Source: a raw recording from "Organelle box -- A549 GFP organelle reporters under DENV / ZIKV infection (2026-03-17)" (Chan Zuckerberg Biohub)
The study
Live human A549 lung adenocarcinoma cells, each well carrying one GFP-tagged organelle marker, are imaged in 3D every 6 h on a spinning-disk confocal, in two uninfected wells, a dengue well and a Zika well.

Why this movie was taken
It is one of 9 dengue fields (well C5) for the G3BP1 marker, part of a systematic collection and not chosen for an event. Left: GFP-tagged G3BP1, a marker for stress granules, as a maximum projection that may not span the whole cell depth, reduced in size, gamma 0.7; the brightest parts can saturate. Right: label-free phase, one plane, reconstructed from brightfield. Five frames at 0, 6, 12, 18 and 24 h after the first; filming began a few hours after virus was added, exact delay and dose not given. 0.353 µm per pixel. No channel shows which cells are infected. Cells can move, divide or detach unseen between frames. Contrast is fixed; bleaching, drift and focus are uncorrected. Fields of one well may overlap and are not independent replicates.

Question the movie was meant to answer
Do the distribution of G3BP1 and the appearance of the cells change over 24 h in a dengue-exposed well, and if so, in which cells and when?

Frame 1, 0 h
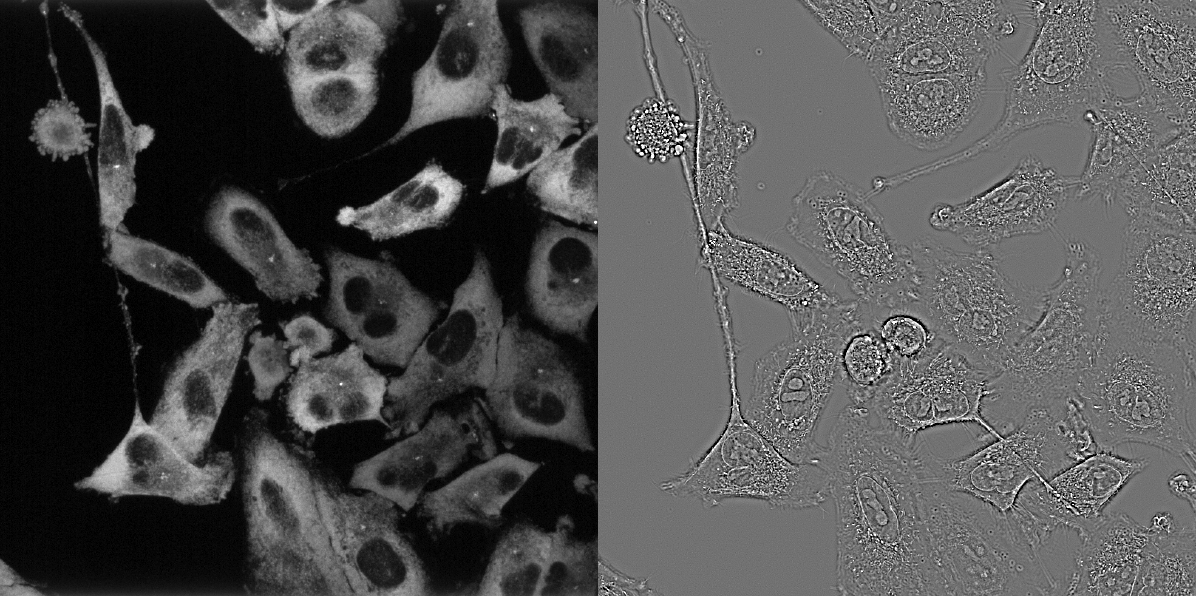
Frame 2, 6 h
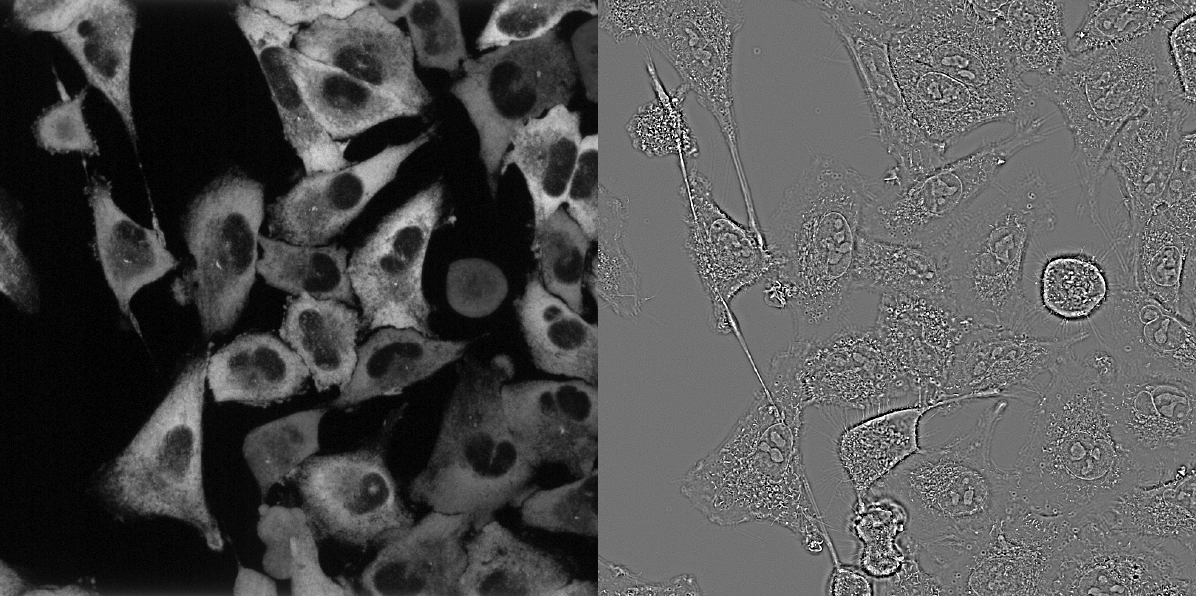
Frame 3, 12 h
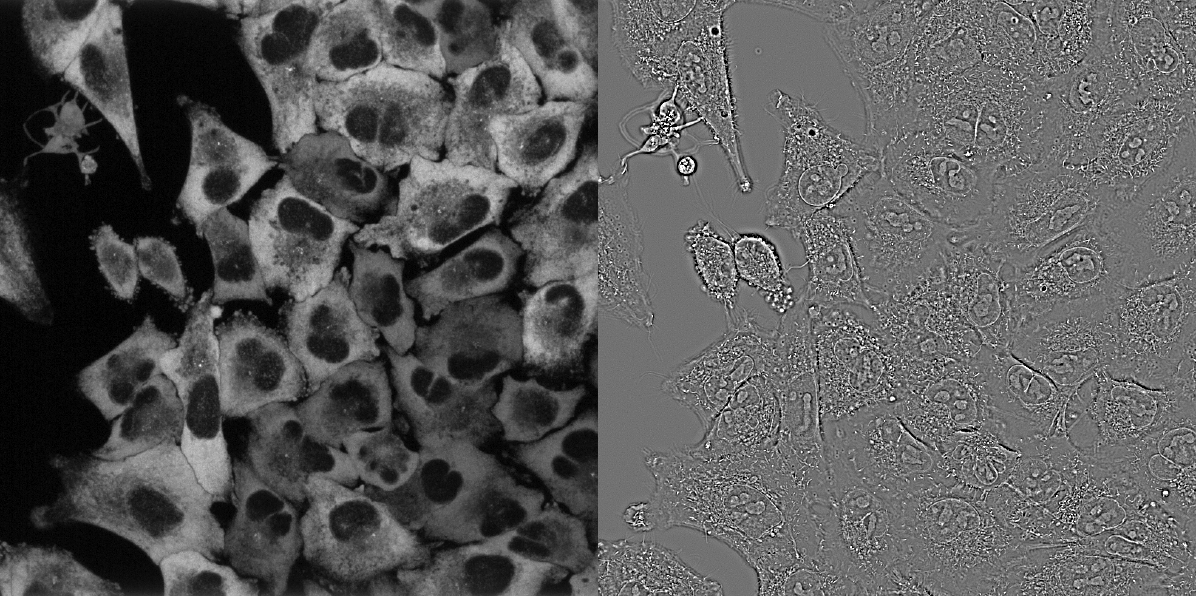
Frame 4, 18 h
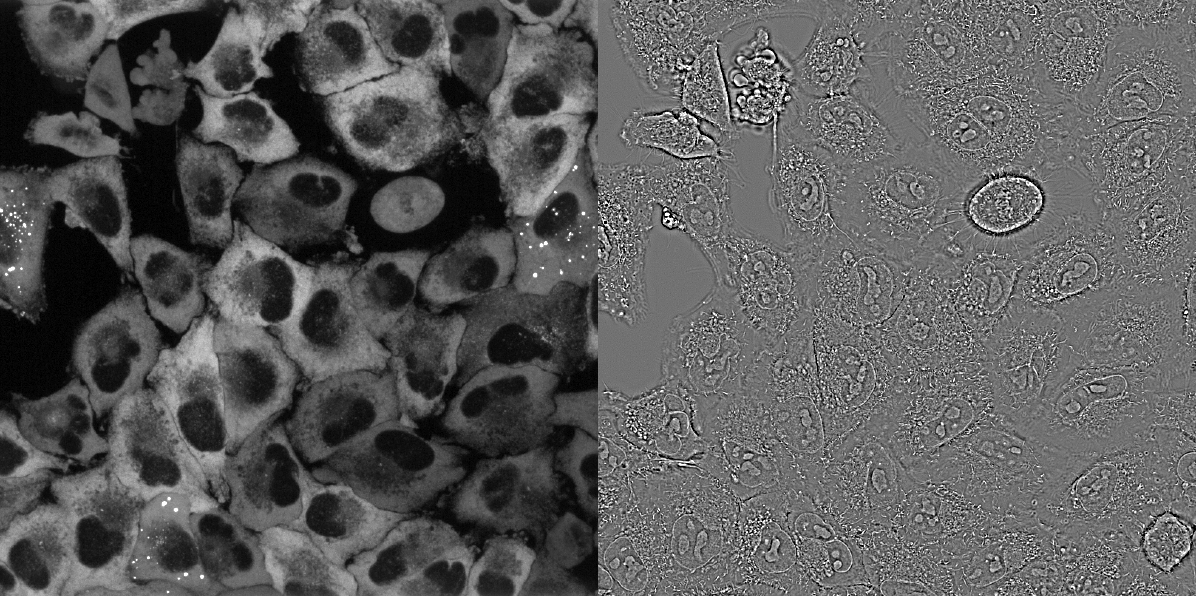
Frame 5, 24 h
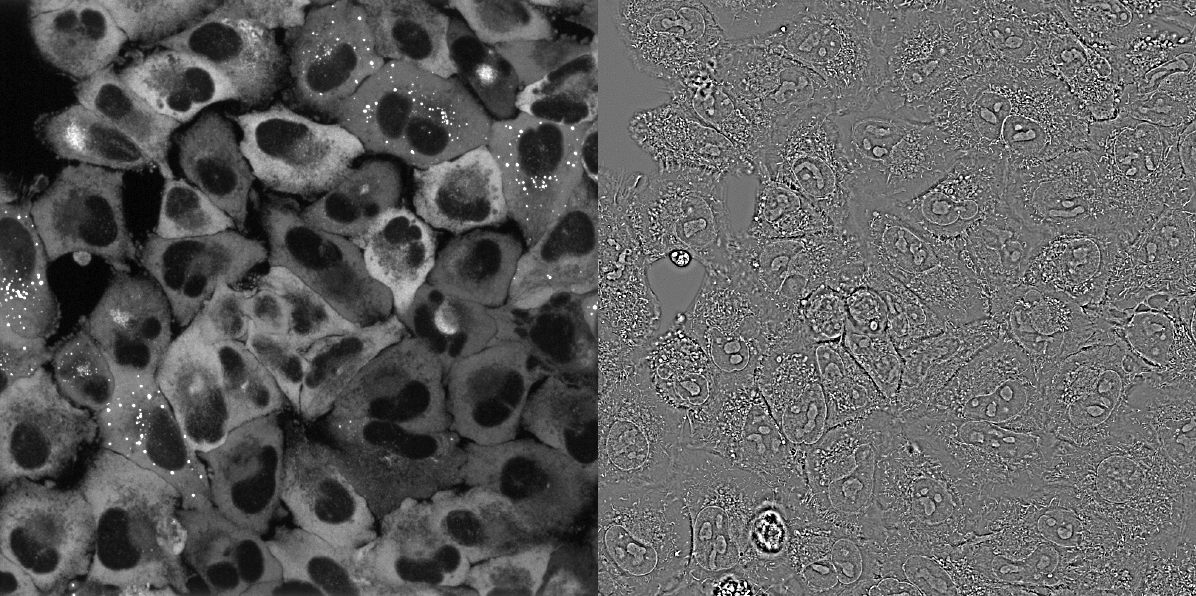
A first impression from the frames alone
Onset of granules coincides with a drop and flattening of the diffuse G3BP1 in one traceable cell. Seen: the probable same cell is among the brighter, mottled cells at 12 and 18 h, with a dim perinuclear zone at 18 h. At 24 h it holds many granules, its diffuse G3BP1 is clearly dimmer and more uniform, and its nuclei are sharply outlined. Several neighbours without granules stay bright in the same frame, so a field-wide intensity loss does not explain it. Inference: the granules look too small to hold all the missing signal, so the cell may also have flattened, or lost G3BP1-GFP through translation arrest or RNase L decay of its mRNA. A fall within 6 h by lost synthesis alone would need fast protein turnover. Smoothing of the organelle texture could mean the endomembranes were reorganised.

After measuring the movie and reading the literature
One granule-forming cell dims and its cytoplasm evens out
In one dengue-exposed field, a followed cell that gained G3BP1 granules between 18 and 24 h lost about 40% of its diffuse G3BP1 signal, two neighbours that also gained granules fell too, and three of four followed neighbours without scattered granules stayed near their earlier level; the cause is untested.

The tests that would settle the cause (whole-cell GFP and height from the stacks, an infection marker, an RNA or translation readout) cannot be run on these movies. What follows is therefore about timing and appearance.

In one dengue-exposed field a binucleate A549 cell can be followed from 12 to 24 h by its paired nuclei and the order of its neighbours. Bright and mottled at 12 and 18 h, it carries many small G3BP1 granules at 24 h, and its remaining cytoplasm is dimmer and even. With display gamma undone, its median falls 39% and its 90th percentile 45% from 18 to 24 h, at nearly constant drawn area. The cell above it falls 31% as it gains granules, and a third, less surely matched, also falls. That is 3 of 3 followed new granule formers. Of 4 followed neighbours without scattered granules, 3 kept their level; one, less surely matched, fell 12%. Small disc samples disagree for some controls. The field median is constant, so bleaching or a field-wide focus change is unlikely.

The drop was traced in none of the 5 other movies. Granule clusters occur in 4 of 4 dengue fields and the Zika field, and essentially not in the one uninfected field opened. Over eight dengue field-frames at 18 and 24 h, the brightest cytoplasm is missing near granules in 8, which few-cell sampling could partly produce, and texture is smoother in 6. But the median near granules is lower in only 3 and higher in 5. In Zika it is higher at all three times, and the early granule areas at 12 h are bright and not smooth. Granule-bearing cells are thus not generally dim, and some seemed dim beforehand.

The maximum projection could produce part of this. A thinner cell offers fewer planes from which to take a bright maximum, clipping hides granule content, and downsizing and gamma change apparent mottling. In the second cell the projected sum falls only 6%, which suits spreading; in the main cell it falls 27%. The granules' visible excess is about one fifth of the main cell's deficit, a rough bound.

PKR-driven arrest and RNase L mRNA decay are reported in dengue-infected A549 and RNase L makes small G3BP1 bodies (PMC7008361), so either could be a trigger; neither is seen here. A modest bulk G3BP1 decrease is known for Zika in Huh7. New is only the same-cell fall and evening-out at granule onset, in 3 cells of one field; no paper accompanies the data.

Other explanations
1. Thinning or swelling with total G3BP1 constant (27%). For: nuclei become sharply outlined, and A's projected sum falls only 6% while its area grows. Against: T's drawn area is nearly unchanged and its projected sum falls 27%. Height was not measured; the needed test cannot be run on a projection.
2. Pure sequestration into granules (13%). For: condensation draws on the diffuse pool and granules are clipped. Against: visible excess is about one fifth of the deficit in T, a rough bound only.
3. Loss of G3BP1-GFP through arrested synthesis, mRNA decay or proteolysis as main cause (8%). For: both responses are known in dengue-infected A549. Against: about 40% in 6 h by lost synthesis alone needs a half-life of about 8 h or less (calculation). Untested.
4. Wrong identity, outline choice, bleaching or focus (7%). For: six unseen hours, outlines not blind, and discs disagree for F and B. Against: neighbour order kept, A falls too, field median constant.
Stress granules and RNase L bodies cannot be told apart here.

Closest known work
Nearest opened: PMC7008361 (passages read): dsRNA-induced RNase L bodies, small round G3BP1 foci in A549, and live GFP-G3BP1 in U-2 OS. Same: many small G3BP1 foci. Differs: poly(I:C), and no diffuse drop or smoothing in the passages read.
PMC8177694 (passages read): dengue-infected A549 often activate RNase L, cell by cell, with GAPDH mRNA loss. Same cell line and virus. Differs: fixed cells at 48 h, RNA readout, no diffuse G3BP1 level in what I read.
PMC10653888 (passages read): PKR-dependent eIF2α phosphorylation peaking at 24 h in dengue- and Zika-infected A549; translation arrest with DENV4 only. Same cell line. Differs: no live G3BP1 in what I read.
PMC6613768 (passages read): modest bulk G3BP1 decrease in Zika-infected Huh7. Differs: bulk blots, other cell line, granules mostly suppressed.
Search openings only, not opened: PMC7307175, PMC13426940, PMC4081823.
Left as new: only the same-cell fall and evening-out of diffuse G3BP1 at granule onset, in 3 cells of one field.

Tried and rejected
Window analysis gave enough granule windows in 3 frames only (texture ratio 0.89 in main at 24 h, 0.71 and 0.71 in Zika), with medians near granules above the rest (0.260 against 0.185 in main); replaced by a check. Hand discs often hit nuclei or edges, so the 'ctl many', D8, D4 and Z7 groups are not used as evidence. Phase registration failed. Tracing converters in DENV_4, DENV_8 and Zika was ambiguous. Annuli from one cell are not independent, so no p values. A blind re-outlining and a null distribution over more granule-free cells were not run: the call budget was spent.

